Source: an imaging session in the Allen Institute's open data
# Somatostatin cells in visual cortex answer a picture on several different schedules

A picture appears for a quarter of a second and vanishes. In the primary visual cortex of one mouse, inhibitory neurons that carry the same genetic label answered this event on very different schedules. Some marked the two moments when the screen changed. Some built up for as long as the picture lasted. Some fell quiet after it ended and then surged, a quarter of a second into a blank screen. Three climbed steeply when a picture failed to arrive, which is the known habit of a different class of interneuron.

The mouse also supplied an experiment of her own. She sat almost still for half an hour and then ran for half an hour. Movement strengthened the slow responses and weakened the fast ones, so it changed the timing of this population's activity as well as its amount.

## The cells and the experiment

Somatostatin (Sst) cells are a major class of cortical inhibitory neuron. The best known, the Martinotti cells, collect excitation from nearby pyramidal neurons and return inhibition to their dendrites. They are inhibited in turn by interneurons that express vasoactive intestinal peptide (VIP). In trained mice performing a task with the same stimulus sequence, Sst cells on average responded to pictures and dipped slightly when one was left out, while VIP cells responded to the omission (iScience 2025, PMC11787536).

The mouse was a female, nearly six months old, whose Sst-lineage cells made the fast calcium indicator GCaMP8s. They also carried the light-gated channel ChRmine, so some excitation by the imaging laser cannot be excluded. Two fields, each 400 µm wide, were imaged one above the other at depths of 177 and 245 µm, roughly layer 2/3. I call their neurons the upper and lower cells. Both fields were sampled 43 times a second, fast enough to resolve events within a single flash.

For an hour she watched eight natural pictures, each flash lasting 250 ms and followed by 500 ms of grey. A picture repeated until another replaced it. There were 4,635 flashes, 351 changes of picture and 163 omitted flashes, with five minutes of blank screen before and after. She had no task and received no reward. The records do not say whether she had been trained on these pictures, so nothing here can be credited to learning.

Of 57 cell-sized objects clear of the fields' edges, 42 responded repeatably to the pictures: 20 upper and 22 lower. The typical cell brightened by about 5% for its best picture, and the strongest by 62%. These percentages are changes in fluorescence after removing the surrounding glow, an indirect measure of firing. The fields also held 76 small fluorescent specks with almost no visual response. They serve as a control, since whatever the specks do is probably not neural.

## Fast cells mark the start and end of a picture, slow cells its duration

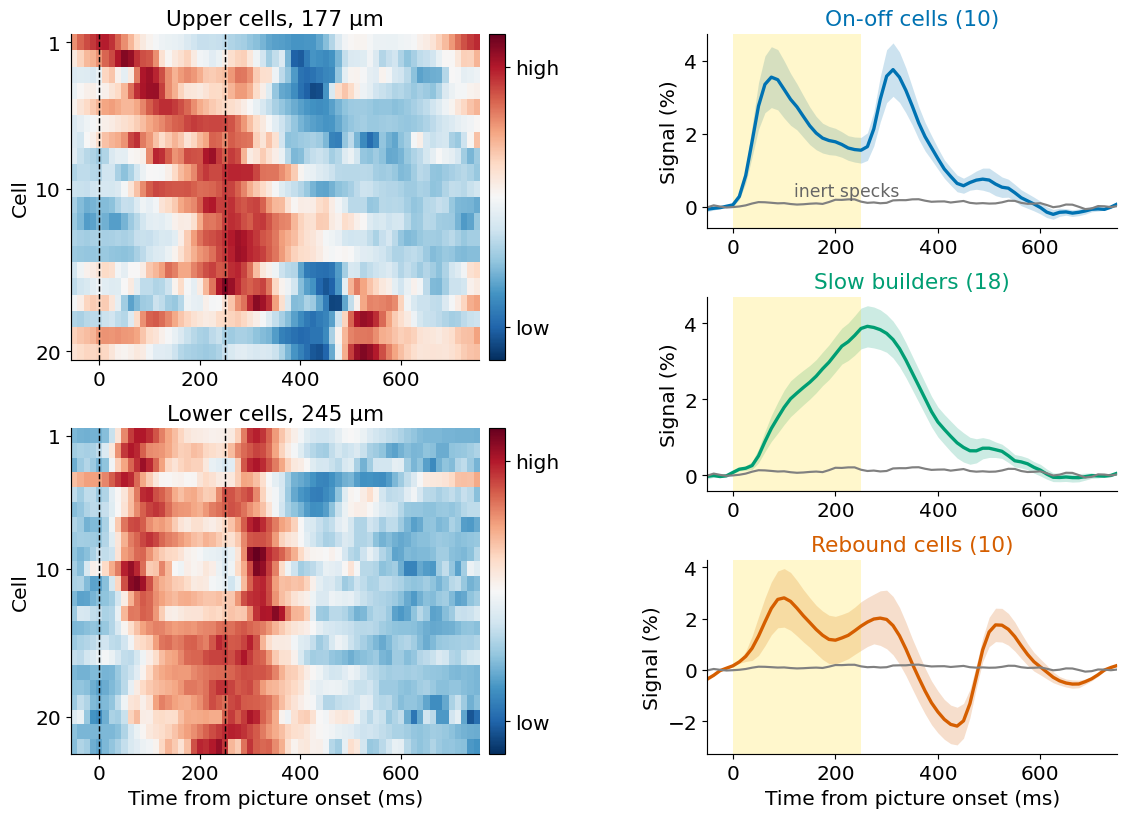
*Left: each row is one cell's average response, scaled to its own range, with the picture between the dashed lines. Right: three recurring time courses. Yellow marks the picture.*

Ten cells gave two brief responses to a flash. These on-off cells peaked 75 ms after the picture appeared, sagged while it stayed, and peaked again 60 ms after it disappeared. All ten were lower cells. None of the 20 upper cells behaved this way, although they lay only 68 µm above (p = 0.0006, but with just one field at each depth). Nine of the ten showed the pattern separately in two interleaved halves of the session. The specks around them carried less than a tenth of their average signal.

Eighteen cells, nine at each depth, were slow builders. They reached half their peak at a median of 135 ms, against 45 ms for the on-off cells, and they peaked only as the picture ended. They were also choosier. A typical slow builder gave more than half its best response to two of the eight pictures, and a typical on-off cell to five.

These names describe tendencies. Counting the rebound cells described next, four cells fitted two descriptions and eight fitted none.

The slow build has a likely explanation. Synapses from pyramidal neurons onto Martinotti cells grow stronger during a train of spikes, so these cells are recruited late (Nature Communications 2018, PMC6173769). Calcium accumulating during steady firing would add to the effect. The on-off cells are probably driven by inputs that are strong from the start. My guess is that they are a faster-spiking kind of Sst cell, closer to the feedforward input from layer 4. Some could be parvalbumin interneurons, which this mouse line is known to mislabel. But those made up only about 3% of labelled cells in layer 2/3 of visual cortex, and 6–10% elsewhere (Frontiers in Neural Circuits 2013, PMC3857604), short of the 10 in 57 seen here.

## The end of a picture starts a quarter-second timer

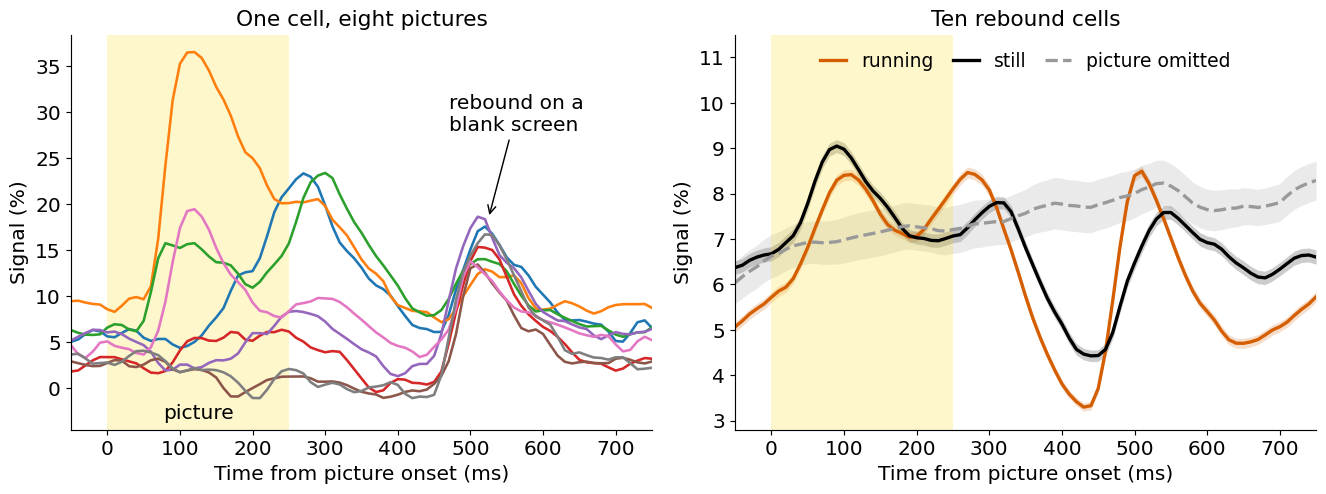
*Left: one upper cell during running, with one line per picture. Right: the average of the ten rebound cells.*

Ten cells, seven of them upper, did something sharply timed while the screen was blank. Their activity sank to a minimum about 185 ms after the picture ended, shot up, and fell again. During running, all ten peaked between 240 and 270 ms after the picture had gone, and the surge lasted about 110 ms. It averaged 4.5% from trough to peak and reached 8–13% in the three strongest cells. The group showed this rise after 83% of flashes during running.

All eight pictures produced it. The cell in the figure was excited by some pictures and suppressed by others, yet it rebounded at the same moment after each. The rebound needed a real picture: at the matching moment after an omitted flash the rise was only 0.7%, within noise. The specks showed none.

An accident of the display reveals what starts the timer. About one flash in five lasted one screen refresh less or more than intended. For pictures lasting 233, 250 and 267 ms, the rebound was half risen at 459, 475 and 495 ms after picture onset. The first response of the on-off cells stayed put, within 5 ms. The rebound therefore follows the picture's disappearance, at a nearly fixed delay of about 225 ms to half height.

Running changed the delay. In the still mouse the rebound was about half as large (2.5%) and peaked 35 ms later. Brief movements during the quiet first half hour already produced the large, early form, so time in the session does not explain the difference.

The likeliest mechanism is a wave of inhibition, or a loss of excitation, set off when the picture ends and followed by abrupt release. On average the peak only just exceeds the level these cells hold during an omission, so the event is as much a gap between two pauses as a burst. Its timing would fit one cycle of the roughly 5 Hz rhythm that familiar stimuli evoke in visual cortex (Journal of Neuroscience 2021, PMC8018737). Two observations weaken that link. No clear train of further cycles followed when the screen stayed blank. And the rebound's size on a given flash was almost unrelated between cells (mean correlation 0.01), although measurement noise could hide a weak shared wave. Nor are the on-off cells likely to cause the pause, because their off response faded with running just as the rebound grew.

## Three cells behave like VIP cells

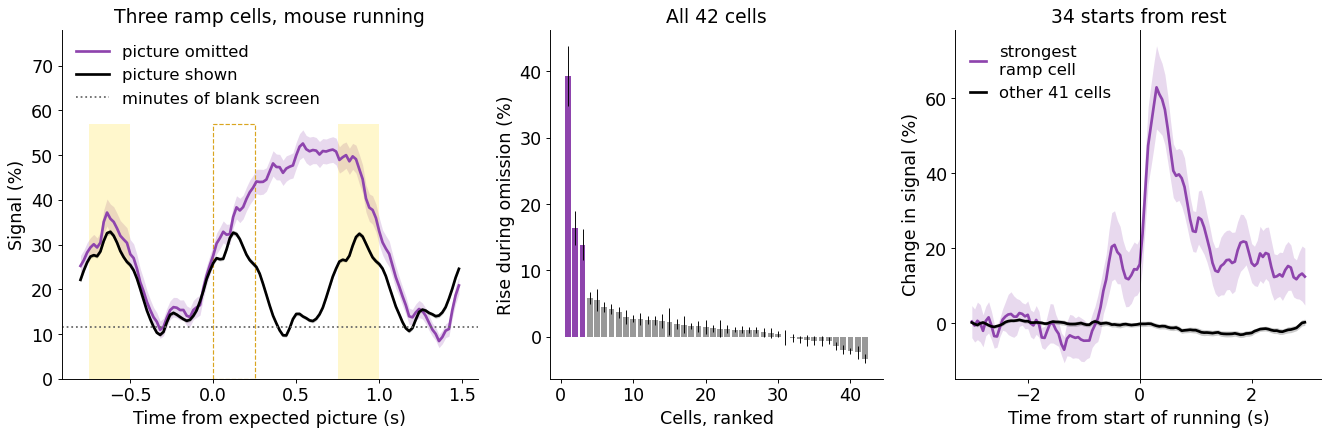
*Left: the three ramp cells around an omitted picture (dashed box). Middle: every cell's rise during omissions. Right: activity as the mouse starts to run.*

When a flash was omitted, 21 of the 42 cells grew significantly more active over the following 0.8 s, and four grew less active. Most of the increases were unremarkable. Eighteen cells rose by 1–6% and ended, on average, near the level they held during minutes of blank screen. They were probably just recovering from the previous picture.

Three upper cells were different. They rose by 14%, 16% and 39%, and the same three stood out in both odd- and even-numbered omissions. During running their signal reached about 50%, against 12% on a prolonged blank screen. In the still mouse it reached two to three times the blank-screen level. Running speed did not change during omissions, and the specks stayed flat.

These ramp cells began climbing roughly 150 ms before each picture was due. Most pictures cut the climb short, and an omission let it continue. The climb was not the tail of a visual response, since it followed pictures that had suppressed the cell. Two of the three were also the most strongly picture-driven cells in the recording, each responding by 36–62% to just two pictures. The third was suppressed by seven of the eight.

Ramping between pictures, suppression by pictures and a larger ramp during omissions are the signature of VIP cells in mice viewing familiar images (eLife 2020, PMC7043888). Finding it under an Sst label is unexpected. These cells may share the input that drives VIP ramps while escaping VIP inhibition, or they may be mislabelled. Only a molecular identification could decide. The ramp also need not be a prediction. A slow rebound from the last picture would look the same, and this sequence never varied its rhythm enough to separate the two.

The strongest ramp cell had a second VIP-like trait. Across 34 starts from rest, it brightened by 47% in the first three quarters of a second of running, peaking about 0.3 s after the wheel began to turn. It did so on a blank screen too. The other two ramp cells did not reliably join it. No cell changed reliably in the three quarters of a second before a start, and the early hump in the figure comes from a minority of starts. These cells gave no dependable warning of movement.

## Movement favours the slow cells over the fast ones

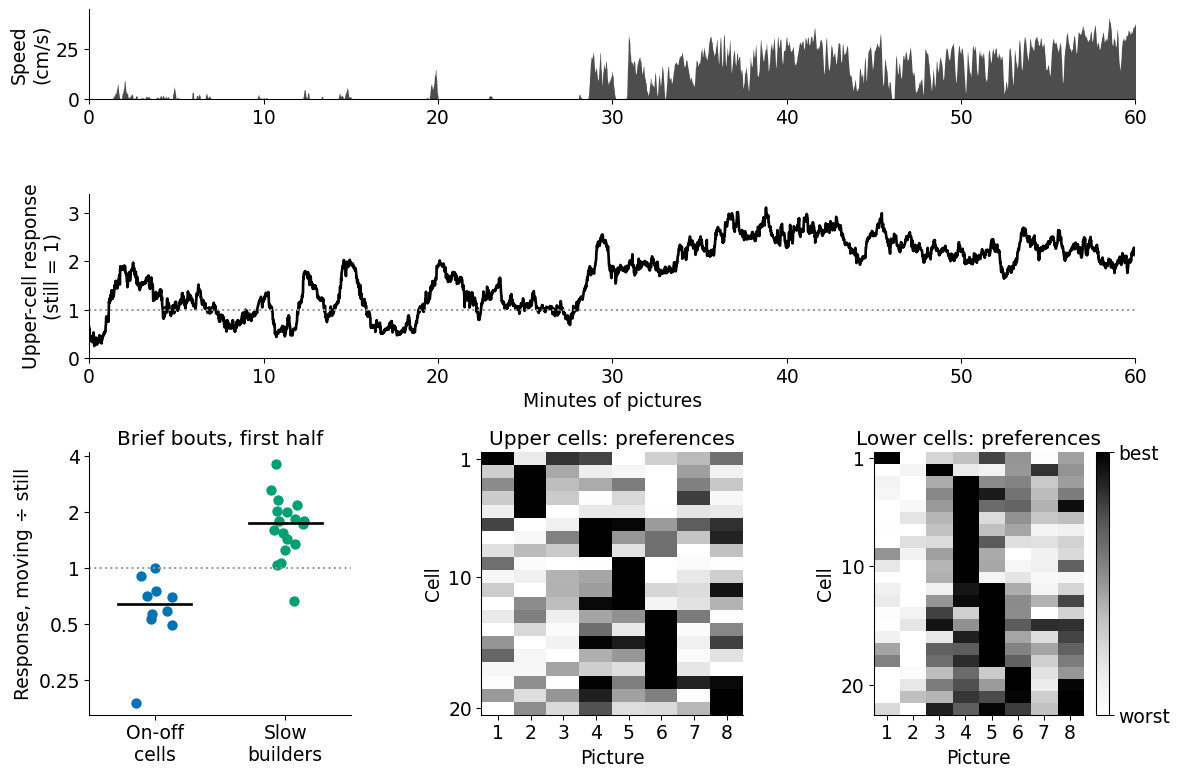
*Top: running speed and the upper cells' response strength across the hour. Bottom left: the effect of brief movement, one dot per cell. Bottom middle and right: each cell's responses to the eight pictures.*

The mouse ran for 4% of the first 28.5 minutes and 88% of the remainder, when her median speed was 21 cm/s. During the long run, the upper cells' flash-locked responses were a median 2.3 times as large as at rest, and 18 of the 20 increased. That agrees with reports that locomotion boosts Sst cells during visual stimulation (eLife 2016, PMC5030095).

Comparing two half hours is risky, however. The lower field slipped about 8 µm in depth, much of it apparently near the start of the long run, while the upper field moved about 2 µm. The slip may be why the lower slow builders showed no consistent gain in the long run (median 1.1-fold). The brief bouts of movement scattered through the first half give a cleaner test. During those bouts, 17 of the 18 slow builders responded more strongly, by a median factor of 1.75. Nine of the ten on-off cells responded more weakly, and that group's median fell to 0.64 of its resting value. Neither effect appeared at that size when the movement record was shifted in time.

In these bouts, slow builders in the lower field gained just as much (1.8-fold) while their on-off neighbours lost. A change in the brightness of the whole field cannot do that. The off response suffered most, falling from 3.3% at rest to 0.9% during bouts and 0.5% during the long run.

The boost looks more like arousal than a measure of speed. Upper cells responded only about 10% more strongly above 25 cm/s than at 5–15 cm/s. The boost also outlasted the movement. For 15 s after a bout, with the wheel at rest, their responses were 1.4 times the resting average, against 0.8 times after long stillness. Pupil size was not available to confirm this reading. The on-off cells, by contrast, recovered within seconds of the wheel stopping, so their loss seems tied to movement itself.

Other work offers a candidate explanation. Among molecularly identified Sst cells, the putative Martinotti type is more active during running, whereas a faster-spiking type marked by the gene Tac1 is most active in quiet, synchronized states (Nature 2022, PMC9279161). Acetylcholine also strengthens the inhibition that Martinotti cells deliver (PMC6173769). The slow builders and on-off cells may be those two types. That match is a guess, but it makes a testable prediction: on-off cells should express Tac1.

## On-off cells agree most about pictures

The lower cells largely shared one ranking of the pictures. Sixteen of the 22 preferred one of the same two, and the average pair's preferences correlated at 0.52. Upper cells spread their favourites over six pictures, and the average pair correlated at only 0.05 (p = 0.0006 for the difference). The contrast held both at rest and during running. It shrank, to 0.23 against about zero, when activity left over from the preceding gap was counted as part of the response. The lower specks shared no preference, which argues against a common background signal.

Much of the contrast reflects which kinds of cell each field held. On-off cells agreed most closely, at 0.73. Slow builders agreed moderately at both depths (0.39 lower, 0.32 upper), and just as well between depths. The other eleven upper cells, mostly ramp and rebound cells, shared no ranking at all. On-off cells may pool a broad, common set of excitatory neurons, which would also explain why they answer so many pictures.

Sideways distance mattered little. Preferences correlated at 0.35 for cells within 100 µm of each other and at 0.27 for cells more than 200 µm apart, a marginal difference. Shared flash-to-flash fluctuations during running fell from 0.10 to 0.05 over the same distances.

Preferences were steady during running. Between the two halves of the long run, a cell's eight responses correlated at a median of 0.82, and 30 of the 42 cells kept their favourite. Between the two halves of the rest period the correlation was 0.69. Across the switch from rest to running it was 0.56, still well above the roughly 0.2 found between different cells. The loss was clearest in the lower field, which drifted. Upper cells, whose resting responses were weak, matched across the switch (about 0.6) no worse than within rest (about 0.5). Movement may reweight a cell's inputs, but this session cannot separate that from drift or a shift in gaze.

## A change of picture lifts some cells and lowers others

In this unrewarded session, a change of picture drew no extra response from the population as a whole. The mean response was 2.2% to a new picture and 2.1% to the same picture after several repeats.

That average hides opposite effects. Nine of the 42 cells responded significantly more to the first showing than to later repeats, and nine responded less, most by 1–3 percentage points. One ramp cell brightened by 99% when its best picture first appeared and by 60% a few repeats later. Cells tended to keep their bias from the resting half hour to the running one (correlation 0.7). Those that favour a fresh picture probably inherit adaptation from excitatory inputs that tire with repetition.

The cells also dimmed by 0.6% on average for a second or two after a change. It is tempting to read this as Sst cells being switched off by novelty, releasing the dendrites they inhibit. But the specks dimmed by 0.7% at the same time, and they also dimmed when the mouse began to run. Changes in blood volume can alter two-photon signals by this much (eLife 2025, PMC12119086), and blood or slight tissue movement is the more likely cause.

These cells, then, differed in when they answered a picture, in which pictures they favoured, and in how repetition and movement changed them. If their calcium signals reflect their output, the resting cortex receives brief, broadly tuned inhibition whenever a picture comes or goes. Once the mouse moves, the balance shifts towards later and more selective inhibition, and the pause and rebound that follow each picture grow sharper. This is one hour in one mouse, and the neurons receiving that inhibition were not recorded.

